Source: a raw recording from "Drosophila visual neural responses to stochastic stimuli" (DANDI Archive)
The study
The authors image neurons of the motion-detection circuit in the optic lobe of living fruit flies by two-photon microscopy during visual stimulation. They alter ion channel expression in single cell types to ask how the timing of inputs to the direction-selective T4 and T5 cells relates to speed tuning.

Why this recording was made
It is one of many, from control and manipulated flies, made to measure the responses of single cell types; nobody chose it for what it shows. This female fly carries RNAi against the calcium channel cacophony in Tm3, an excitatory input to T4. Tm3 axons express GCaMP6f (grey, brighter when calcium rises; 930 nm excitation). One panel, 195 frames, 0 to 59.69 s, about 0.31 s apart, each averaging 4 raw frames, so faster changes are blurred. Timing assumes 13 Hz; the series header says 3 Hz, taken to be an error. It is an excerpt (raw frames 3259-4038 of 11577), apparently already motion-corrected, lightly smoothed, with fixed contrast and no bleaching correction. Scale, orientation and stimulus times are not recorded. Stripes or uniform flicker are probably stray stimulus light.

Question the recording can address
Does calcium signal in these Tm3 axons change over the minute, and if so where, when and how uniformly?

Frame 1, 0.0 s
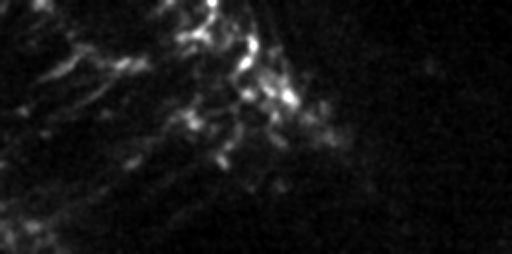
Tm3 neurons carry brightness-increase signals through the fly's medulla. In other work, the lamina neuron L1 hyperpolarises when light rises, while its target Tm3 responds with the opposite sign; this ON selectivity needs glutamatergic inhibition through GluClα and also GABAergic inhibition through Rdl (PMC6845231). Voltage-gated channels then let calcium into the depolarised Tm3 terminals, which release acetylcholine onto T4 dendrites in medulla layer 10; Tm3 axons continue to the lobula. Cacophony is the pore-forming subunit of the Cav2-type channel that supplies much of this presynaptic calcium. Its knockdown should therefore weaken or reshape the terminal signal, though how much channel remains here is unknown, and this one recording has no control beside it.

At this moment the axons form a cluster of bright swellings joined by thin processes, with fainter, roughly parallel neurites running away from it toward another dim patch. The swellings are probably presynaptic boutons, but the frame does not identify the layer or show which branches belong to one cell. Their brightness cannot yet be read as activity: GCaMP6f fluorescence also depends on how much indicator each neurite holds, its thickness and its position in the focal plane. Only changes from this starting level, compared between boutons, can show whether calcium is moving.

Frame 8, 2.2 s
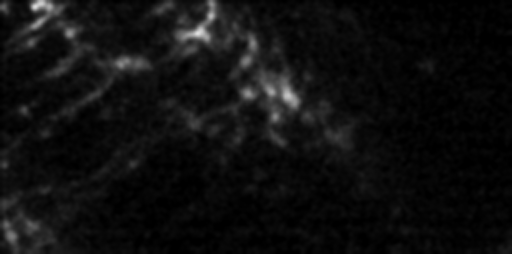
Calcium probably rises and falls at different times in different Tm3 neurites. One elongated swelling, the process attached to it and the lower branch of a nearby fork brighten together by 0.3–0.6 s, then fade over the next second or so. A neighbouring chain of boutons peaks near 0.3 s and also dims, and the lower boutons fall from the start, the lowest nearly vanishing by 1.5 s. Meanwhile the far upper-left neurites and the fork's uppermost bouton brighten later, roughly doubling between 1.2 and 1.8 s. Opposite changes in one field argue against a uniform shift in illumination or bleaching.

Tm3 cells lie in a map of visual space, each drawing input from several neighbouring columns (PMC5435463), so a spatially varying stimulus could drive them out of step; without stimulus times this is a guess. The fading would fit calcium extrusion and buffering, slowed by GCaMP6f unbinding. A slight focal shift could contribute, because some thin processes become clearer as nearby boutons dim. Calcium entry evidently persists despite the knockdown if these rises are real, but its size cannot be judged without controls.

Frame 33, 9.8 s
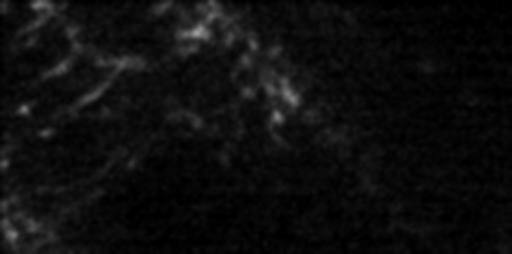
Different groups of Tm3 neurites probably load with calcium in turn. The elongated swelling and its attached process brighten to a peak near 4.0–4.3 s, and the fork and far upper-left neurites follow to a high near 4.6 s, while the main bouton cluster is dim. By 6.2 s the pattern has reversed: those neurites have faded and the cluster is bright, with faint boutons below it becoming visible. At 7.4 s the cluster is already weaker, while a lower long neurite and the distant patch it runs toward are relatively bright. By 9.8 s most of the field is dim, though the attached process has partly recovered.

This alternation strengthens the case for separately driven cells, perhaps as light crosses their receptive fields. Most structures brighten in place, favouring calcium over movement, but a small focal shift could explain the faint boutons that come and go. Calcium in the thin processes could enter through residual Cacophony or other voltage-gated channels, which this recording cannot separate. Bleaching alone cannot produce the late rises, but may add to the final dimming.

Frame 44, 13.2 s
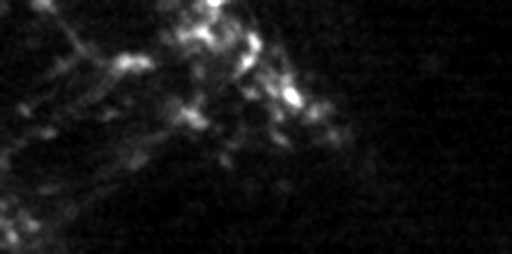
Calcium probably rises first along single Tm3 neurites, then across many boutons at once. At 10.5 s a bouton below the main cluster, the long neurite leading from it and the distant patch brighten together, then mostly fade by 11.1 s. This shared timing suggests the signal spans connected parts of one axon or a few neighbouring axons, and the fall is plausible for GCaMP6f. The elongated swelling and its attached process brighten next, from 11.4 s onward, with a brief rise in the fork's lower branch at the start.

Between 12.9 and 13.2 s, within a single 0.3 s step, much of the main cluster and the lower bouton become bright. Near-synchronous depolarisation of several cells, perhaps by a broad brightness increase, would fit. However, the attached process blurs and dims while its swelling stays bright, and a different thin process appears near the fork, so the focal plane probably shifted too. The similar reversal at 6.2 s is therefore weaker evidence for separately driven cells than I suggested.

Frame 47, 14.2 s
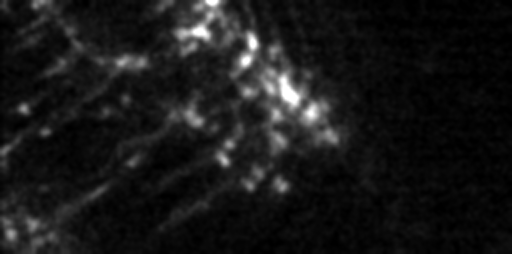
Calcium probably stays high in the main Tm3 cluster while it rises, bouton by bouton, in terminals below. The largest swelling remains bright throughout, too near the display maximum to judge its peak, and its lower neighbours strengthen. The faint lower boutons become distinct by 13.8 s and are brighter still at 14.2 s, together with two long neurites running away beneath them. The elongated swelling instead holds until 13.8 s and then fades, and the upper bouton chain weakens from about 13.5 s.

A staggered recruitment of neighbouring columns could produce this order, with depolarisation admitting calcium into both terminals and axons. A tilt of the focal plane could do so too, since whole neurites come into view at once. The attached process is sharp again by 13.8 s, so its blurring at 13.2 s was probably brief tissue movement. The cluster stays bright after that, which favours a real calcium rise there, though a lasting change of plane is not excluded.

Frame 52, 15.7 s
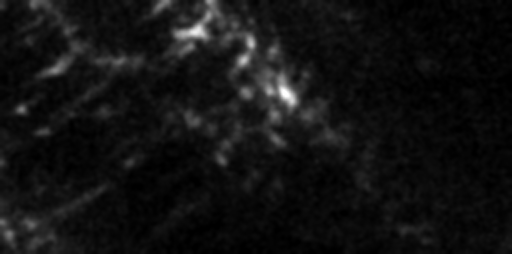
Calcium probably clears first from the lower Tm3 boutons and the outer edge of the main cluster, while the largest swelling keeps its signal. The lowest boutons dim by 14.5 s and are faint by 15.1 s; the outer neighbours of the largest swelling fade over the same period. This speed is plausible for calcium extrusion plus GCaMP6f unbinding. The largest swelling is visibly weaker only by 15.7 s, perhaps because its drive lasts longer, but its near-maximal display could hide an earlier decline.

Movement remains a serious alternative. A thin fibre beyond the cluster appears at 15.1 s and fades, the attached process fades, returns and fades again, and the upper bouton chain dips at 14.8 s, recovers, then dims. Because the boutons last to appear are among the first to go while new structures enter view, my staggered-recruitment reading at 14.2 s is weaker. A branch of the upper-left fork brightens at 15.7 s, so the fading is not uniform.

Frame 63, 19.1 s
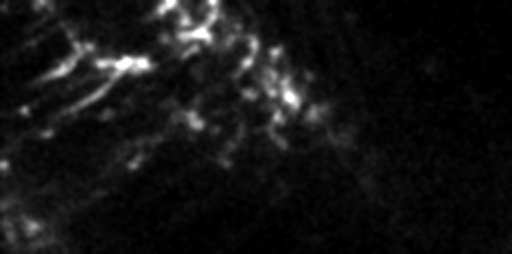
Tm3 axons probably load with calcium in one small group first, then in most of the field. The bouton below the main cluster, the long neurite leading from it and the distant patch brighten together at 16.3 s, the bouton most clearly, and by 16.9 s they have faded. The same set rose together at 10.5 s, which supports their belonging to one axon or a few axons driven alike. Most of the field then stays dim until 18.5 s, although the largest swelling remains relatively bright.

Between 18.5 and 19.1 s the elongated swelling, its attached process, the upper-left fork and the branched neurite brighten strongly. The main cluster surges with them: its upper bouton chain roughly doubles, and the bouton above the largest swelling and the bouton below the cluster rise too, while the largest swelling, nearer the display maximum, gains less. Strong, near-synchronous depolarisation of many neighbouring axons would fit, with calcium entering both swellings and processes. Tissue is blurred at 18.5 s and sharper from 18.8 s, so refocusing probably exaggerates the jump. It is unlikely to be the whole cause, because the swelling and process were also well resolved at 17.8 s but much dimmer.

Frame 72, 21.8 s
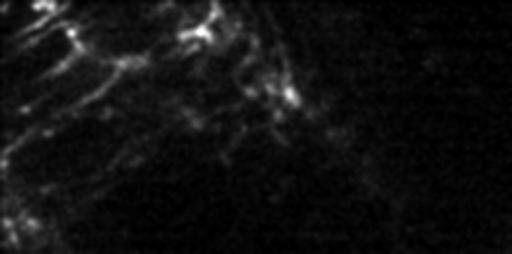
Calcium probably enters the elongated swelling, its attached process and the neighbouring fork in a second pulse. The swelling and process peak at 19.4 s, all three dim by 20.0 s, reach a high again at 20.6 s, and have fallen sharply by 21.5 s. Repeated depolarisation of the same axons would explain this, with clearance in between. The bouton below the cluster pulses at the same two moments, at 19.4 and 20.6 s, so it shares this drive for now. The branched neurite stays bright with only shallow dips, and the largest swelling declines slowly while the upper bouton chain and the cluster's outer members fade.

Tissue also moved: a thin fibre beside the largest swelling comes and goes, and the first dip coincides with blurring of the attached process, so that dip may be partly focal. The final fall is harder to dismiss, because at 21.8 s the process is dim yet sharp and traceable farther than at 19.1 s. The far upper-left neurites rise instead, more than doubling between 20.9 and 21.8 s, and the fork's uppermost bouton stays bright, so neighbouring axons are probably driven later rather than all clearing together.

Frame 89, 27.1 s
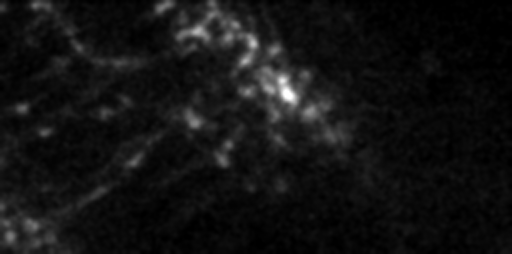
Calcium probably falls across most of the Tm3 axons, then enters many terminals together. The fork and attached process first brighten once more, at 22.2–22.5 s, as the far upper-left neurites peak, while the largest swelling and the branched neurite are fading; by 23.7 s all are much dimmer, and most of the field is faint by 25.2 s. From 25.8 s the main cluster, the bouton below it, its long neurite and the distant patch brighten, and the lower boutons join by 26.2 s. By 27.1 s the upper bouton chain is stronger too. This recovery rules out bleaching as the main cause of the fading.

Near-synchronous depolarisation of several cells fits, as at 13.2 s. The largest swelling was well resolved yet dim at 24.6 s, then brightened in place, so focus alone is unlikely. The elongated swelling brightens at 26.2 s but is faint by 27.1 s, and the fork stays dim, suggesting different drive. However, its attached process is lost while a curved neurite toward the fork stays visible, so some plane shift probably contributes.

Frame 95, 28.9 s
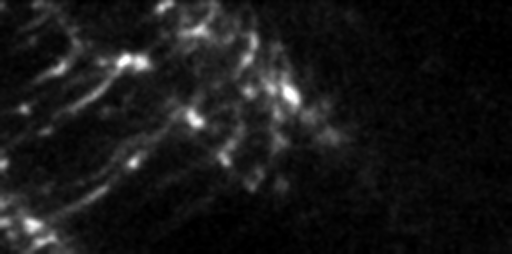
Calcium probably peaks in the lowest Tm3 boutons first, then surges in two axon groups nearer the fork. The lowest pair strengthens by 27.7–28.0 s, with a first rise of the bouton below the cluster and its long neurite at 28.0 s; the pair is faint again by 28.9 s, when the cluster's outer members are also weaker. The elongated swelling brightens gradually to 28.3 s, pauses, then jumps with its attached process at 28.9 s. The bouton below the cluster, its long neurite and the distant patch climb again at the same moment, to a higher level. Those sets peaked apart around 10.5–12.6 s, so their drive can overlap without being shared, as might happen if neighbouring cells see related but not identical light changes.

The attached process was already traceable and fairly sharp at 28.6 s but much dimmer, so the last jump is probably mostly calcium. Its return from 27.4 s, as the curved neurite toward the fork fades, supports a plane shift around 27.1 s, which weakens my reading of different drive there. The largest swelling stays near the display maximum, hiding any modest change.

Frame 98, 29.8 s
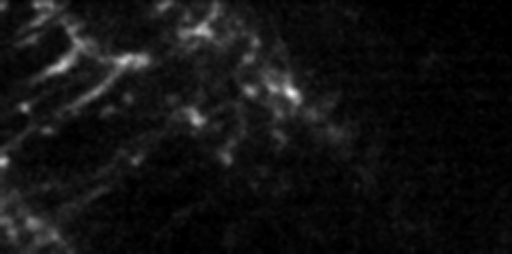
Calcium probably peaks together in two Tm3 axon groups and then clears from both. The elongated swelling and its attached process reach a high at 29.2 s, as do the bouton below the cluster, its long neurite and the distant patch. All are weaker by 29.5 s and much dimmer by 29.8 s. A brief shared depolarisation followed by extrusion, buffering and GCaMP6f unbinding would fit, although 0.3 s sampling could hide a short lag between groups. The largest swelling, the upper bouton chain and the lowest boutons were already declining by 29.2 s, so their drive probably ended earlier.

The fork behaves differently: its lower branch brightens at 29.2 s and stays relatively bright, while its link toward the elongated swelling and the neurites beyond it become clearer. Small spots also appear between the fading groups, so the plane probably shifted slightly. The attached process stays sharp as it dims, which favours a real calcium fall there; the thinner long neurite is less certain.

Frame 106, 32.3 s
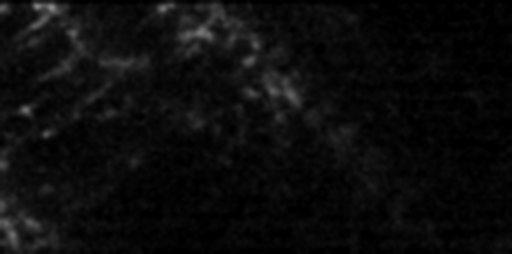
Calcium probably enters the elongated swelling, its attached process and the fork's lower branch in two more pulses, then clears. All three are bright at 30.2 s, dimmer at 30.8 s, bright again at 31.1 s and faint by 32.0 s. With the 29.2 s peak, the swelling and process have risen three times roughly a second apart, which suggests repeated depolarisation; the fork now shares that timing, so its separate behaviour at 29.8 s was brief. The upper bouton chain brightens briefly at 30.5–30.8 s, just as those neurites dip. The bouton below the cluster, the lowest boutons and the distant patch instead fade without clear pulses, consistent with separate drive, while the largest swelling declines more slowly.

Two small boutons beside the attached process change little throughout, which argues against a general loss of light or focus. They do not exclude a local tilt: the elongated swelling looks broken into spots at 30.8 s and thinner by 32.3 s, so movement probably exaggerates the dip, the chain's brief appearance and the final loss.

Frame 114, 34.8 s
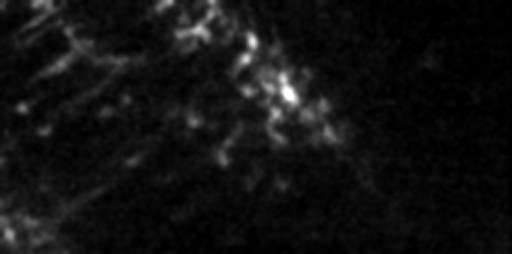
Calcium probably rises in two stages in the main Tm3 cluster: a weak rise in a few boutons, then strong entry into many. After a dim start, the largest swelling and the bouton just beneath it brighten modestly by 33.2 s and hold. Between 33.8 and 34.5 s the largest swelling surges along with the upper bouton chain, and by 34.8 s the lower and outer boutons are stronger too. Broad depolarisation of several columns would fit, as at 26.2 s.

The largest swelling was already resolved at 33.8 s and brightens in place, so calcium probably dominates there. Some recruitment may still be focal, because a small bouton beside the chain appears at 34.5 s and fades at once.

Other axons are out of step. The distant patch brightens around 33.2–33.8 s but is dimmer during the surge, while the elongated swelling and its attached process stay weak. The fork's lower branch brightens only at 34.8 s, but its changing outline makes a plane shift possible.

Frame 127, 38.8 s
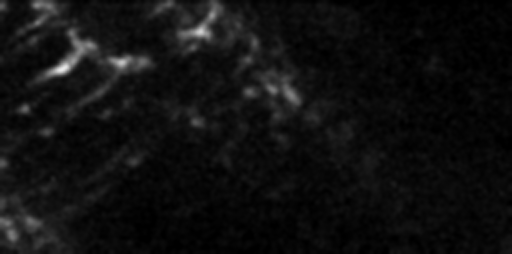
Calcium probably clears from the main Tm3 cluster over about three seconds while the elongated swelling and the fork are driven twice. The upper bouton chain is declining by 35.4 s, as the outer boutons strengthen. The largest swelling stays near the display maximum to 36.0 s, then dims stepwise and is weak by 38.8 s. The lower boutons fade by 36.9 s and do not return when the tissue looks sharper at 37.5 s. The branched neurite and two small boutons near the attached process change much less, so general loss of light is unlikely; the slow decline may reflect waning drive rather than clearance alone.

The bouton below the cluster, its long neurite and the distant patch rise together again, peaking near 36.0 s, which strengthens their grouping. The elongated swelling, attached process and fork's lower branch brighten then too, the swelling peaking at 36.6 s, and fade by 38.2 s. From 38.5 s the fork surges past its earlier level while the swelling recovers only about half of its earlier rise, probably from renewed but unequal depolarisation. At 36.9 s the swelling stays bright while its process vanishes, so blurring or a plane shift probably contributes there.

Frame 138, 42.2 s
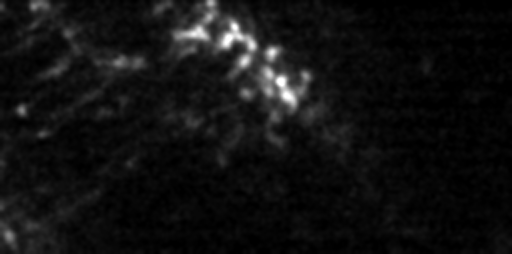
Calcium probably clears from the elongated swelling and the fork, returns in one more pulse, and then enters the main Tm3 cluster abruptly. The swelling and the fork's lower branch are much weaker by 39.1 s, brighten again at 39.7 s, about a second after their last peak, and are dim by 40.6 s. The attached process and the bouton below the cluster rise briefly with them, so a repeated depolarisation is likely. Far upper-left neurites brighten at 40.0 s and again at 40.9 s and fade by 41.5 s, later than the fork and consistent with separate drive.

The cluster stays dim until 41.5 s. By 42.2 s its upper chain, largest swelling and outer boutons are intense, while the branched neurite rises less. Most were already resolved, so this is probably calcium entry during near-synchronous depolarisation; sharper focus may help reveal the outer boutons. The lower boutons are only faint, and the bouton below the cluster, its long neurite and the distant patch weaken after a slight rise at 41.2 s, so not every cell is recruited.

The cluster surges since 13.2 s have begun roughly 5.5 to 9 s apart, so a repeated stimulus is possible but any rhythm is loose.

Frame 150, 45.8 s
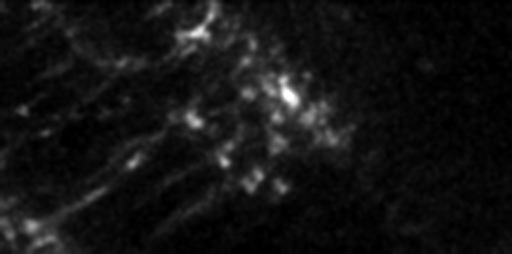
Calcium probably clears from the upper bouton chain while other Tm3 terminals are recruited later. The elongated swelling brightens with the surge, peaking at 42.5 s, and has faded by 43.4 s, while its attached process gains little. The chain is brightest at 42.8 s and much weaker by 44.0 s, but the branched neurite declines less. The outer edge beneath the largest swelling brightens at 43.4 s, and by 44.0 s the bouton below the cluster, its long neurite and the distant patch light up together. That set fades by 45.2 s and rises again at 45.8 s, now with the lower boutons and the long neurites beneath them. Cells passed over at 42.2 s were therefore probably driven later, as might happen if light changes reach neighbouring receptive fields at different times.

A thin fibre beside the cluster shows at 44.6–45.2 s as the attached process is lost, so a plane shift may deepen the dip and exaggerate the final recruitment. The chain's fall is firmer, because its boutons stay resolved as they dim. The largest swelling remains near the display maximum.

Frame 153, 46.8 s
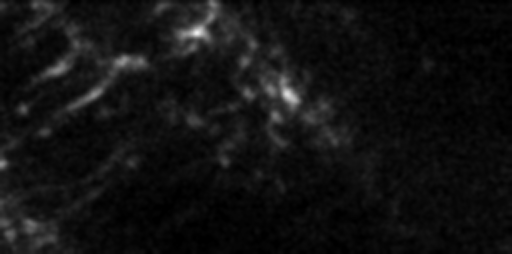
Calcium probably clears from the lower Tm3 terminals and then enters the elongated swelling and its attached process abruptly. The lower boutons, the bouton below the cluster and its long neurite dim stepwise from 46.2 s, and the lowest boutons are almost gone by 46.8 s. They keep their outlines at first, so extrusion and GCaMP6f unbinding plausibly explain much of the loss. The fork's lower branch strengthens from 46.2 s, but the swelling and process jump only at 46.8 s, which suggests neighbouring axons driven at different times. The largest swelling leaves its long plateau, losing about a third of its signal between 46.2 and 46.8 s, while the branched neurite and two small boutons near the process change little, so light has not fallen generally.

The lower boutons disappear as the attached process returns, the reverse of the exchange at 45.8 s, and a different thin strand appears beside the long neurite. A rocking focal plane could produce part of both exchanges. The process was already traceable at 46.5 s, though, so its jump is probably partly calcium.

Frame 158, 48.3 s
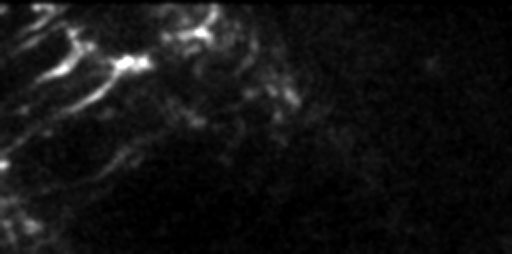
Calcium probably enters the elongated swelling and its attached process in two pulses, the second also strongly recruiting the fork and neurites beyond it. The swelling climbs to a high at 47.4–47.7 s, while its process gains less. Both dim at 48.0 s, then surge with the fork at 48.3 s. Repeated depolarisation roughly a second apart would fit, as at 29–31 s. The two small boutons near the process also weaken at 48.0 s, so blurring probably deepens that dip. They barely recover at 48.3 s, however, and the process and fork are much brighter than when similarly sharp at 47.4 s, so the surge is probably mostly calcium.

The bouton below the cluster, its long neurite and the distant patch rise briefly at 47.1–47.4 s, then fade, again as a set. The largest swelling is weaker by 48.3 s, consistent with waning drive. But a curved fibre appears beside the cluster and a different strand replaces the long neurite, so a plane shift may contribute there.

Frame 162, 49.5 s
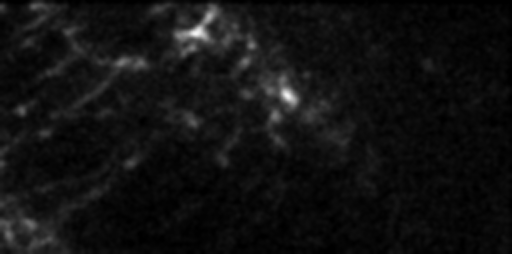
Calcium probably clears from the elongated swelling, its attached process and the fork, and then enters the largest swelling of the main Tm3 cluster. The fork falls fastest, losing most of its signal by 48.9 s, while the elongated swelling dims stepwise to 49.5 s. Their process stays traceable as it fades, one small bouton beside it becomes brighter, and the branched neurite holds its signal, so extrusion, buffering and GCaMP6f unbinding explain this better than lost focus. The fork's faster loss could mean that its drive ended earlier or that it clears calcium faster.

The largest swelling jumps only at 49.5 s. It was already resolved, so renewed depolarisation is likely there. The lower boutons and the neurites beneath them emerge from 49.2 s, but the strand that replaced the long neurite had already vanished, so returning focus may account for much of that. The upper bouton chain strengthens only slightly, so this is not yet a cluster-wide surge.

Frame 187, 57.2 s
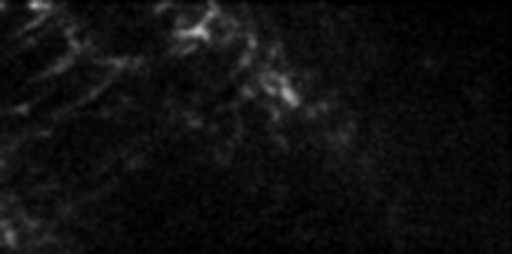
Calcium probably enters the fork and the attached process first, then the far upper-left neurites. The fork's lower branch rises at 50.2 s, is still strong with the process at 50.8 s and much weaker by 52.0 s, when the far neurites and the fork's uppermost bouton approach a high at 52.3 s; these fade by 53.5 s. The same order followed the 38.8 s surge, so neighbouring axons may be driven in turn, perhaps as light crosses their receptive fields. The small boutons beside the process change far less, favouring calcium over general refocusing.

The largest swelling weakens from 50.8 s to a low near 52.6 s. At 54.5 s it recovers partly, along with the upper bouton chain and the elongated swelling, but this rise is small compared with the cluster's earlier surges. The bouton below the cluster and its long neurite recover slightly by 54.8 s, then fade. At 56.0 s even the small boutons dim, so blurring probably contributes. The fork and process recover briefly at 56.9 s and weaken again by 57.2 s, while the long neurite and distant patch remain faint.

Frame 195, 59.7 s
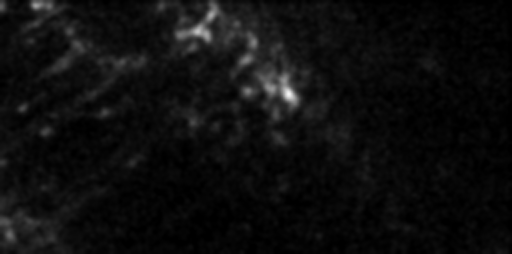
Calcium probably enters the main Tm3 cluster first, then the elongated swelling, its attached process and the fork. By 58.2 s the upper bouton chain, the largest swelling and the bouton just above it are brighter; the other set jumps only at 58.5 s. The branched neurite changes little. The chain weakens by 58.8 s, and the process and fork fade by 59.1 s. The largest swelling falls at 59.1 s as well, then brightens again with a weaker recovery of the chain, so renewed drive, rather than slow clearance, probably keeps it bright at the end.

The two small boutons beside the process sharpen at 58.5 s, so refocusing probably exaggerates that jump. They remain distinct as the process dims, which favours a real calcium fall.

This rise follows the 49.5 s one by about 8.5 s, within the loose spacing of earlier surges, but its unequal recruitment keeps any rhythm uncertain. Over the minute, calcium signal probably changed repeatedly and unevenly across these axons; whether the knockdown altered it cannot be judged without controls.

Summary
Tm3 neurons relay light increases to T4 cells. Depolarisation opens voltage-gated calcium channels in their terminals, and calcium triggers acetylcholine release; extrusion and buffering then clear it. Cacophony knockdown should weaken this entry, yet GCaMP6f signal probably rose and fell repeatedly here, so some calcium entry appears to persist.

Different groups of neurites were active on partly different schedules. The main bouton cluster was bright at the start and brightened again at 6.2, 13.2, 18.8, 25.8–27.1, 34.5 and 42.2 s, with partial rises at 49.5 and 58.2 s. The elongated swelling and its attached process mostly followed other times, with the swelling near 4.3, 19.4–20.6, 29.2–31.1, 36.6 and 47.5–48.3 s, often with the fork, although the swelling also brightened during the 13.2 and 42.2 s surges. The far upper-left neurites sometimes followed the fork by one to two seconds. The bouton below the cluster, its long neurite and the distant patch rose at 10.5, 16.3, 19.4, 29.2, 36.0 and 44.0–47.4 s, overlapping partly with both other groups. Separately driven neighbouring cells could produce this pattern, although tissue movement exaggerated several changes. By 59.7 s most signals were weak again, but the largest swelling was still bright.

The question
The movie answers it partly. Calcium signal very probably changes over the minute, and unevenly. The elongated swelling and its process are bright at 29.8 s but dim at 45.8 s, when the lower boutons are distinct; those boutons are nearly lost at 59.7 s. Opposite changes in one field argue against bleaching or a uniform light shift, and the dark tissue-free area does not brighten with the axons. The firmest events occur in neurites already resolved before they brighten, such as the largest swelling at 33.8–34.5 s and the process at 28.6–28.9 s. The lower boutons and thin fibres are less certain because focus shifted.

In an excerpt from another knockdown fly, nearly all bright spots rise and fall together, high for about 5 s in every 10 s, as full-field light steps might produce. Tm3 calcium signals can therefore probably still follow a common drive despite this knockdown. An excerpt from a control fly fluctuates unevenly, so asynchrony alone is not a knockdown effect. Stimuli and contrast differ or are unknown, so amplitudes, stimulus locking and any effect of the knockdown remain undetermined.

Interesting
1. The bouton below the cluster, its long neurite and the distant patch repeatedly rise together (correlation 0.92 between the bouton and a varicosity along the neurite's path, 0.70 with the patch). They may belong to one axon carrying calcium signals across separate arbors. I am moderately confident of the shared timing, less of the anatomy, since the patch also brightens alone near 33.5 s. Sparse labelling with volumetric imaging would test it.

2. The elongated swelling and its process pulsed at about one-second intervals (19.4 and 20.6 s; 29.2, 30.2 and 31.1 s; near 47.5 and 48.3 s), as did the swelling and fork at 38.8 and 39.7 s. This could reflect repeated stimulation or intrinsic rhythm. Confidence is low to moderate, since some dips involve blurring. Unaveraged frames aligned to stimulus times, plus recordings in darkness, would distinguish these.

3. The largest swelling outlasted the upper bouton chain after 34.5 s and most clearly after 42.2 s, staying near its maximum for about three seconds while the chain returned to its starting level. Terminals may differ in drive, residual channels or calcium clearance. Confidence is moderate for the difference in duration, because display saturation hides its peak, and low for cause: after 58.2 s both fell together before the swelling was apparently driven again. Unsaturated decay measurements after brief full-field flashes, in control and knockdown flies, would test it.

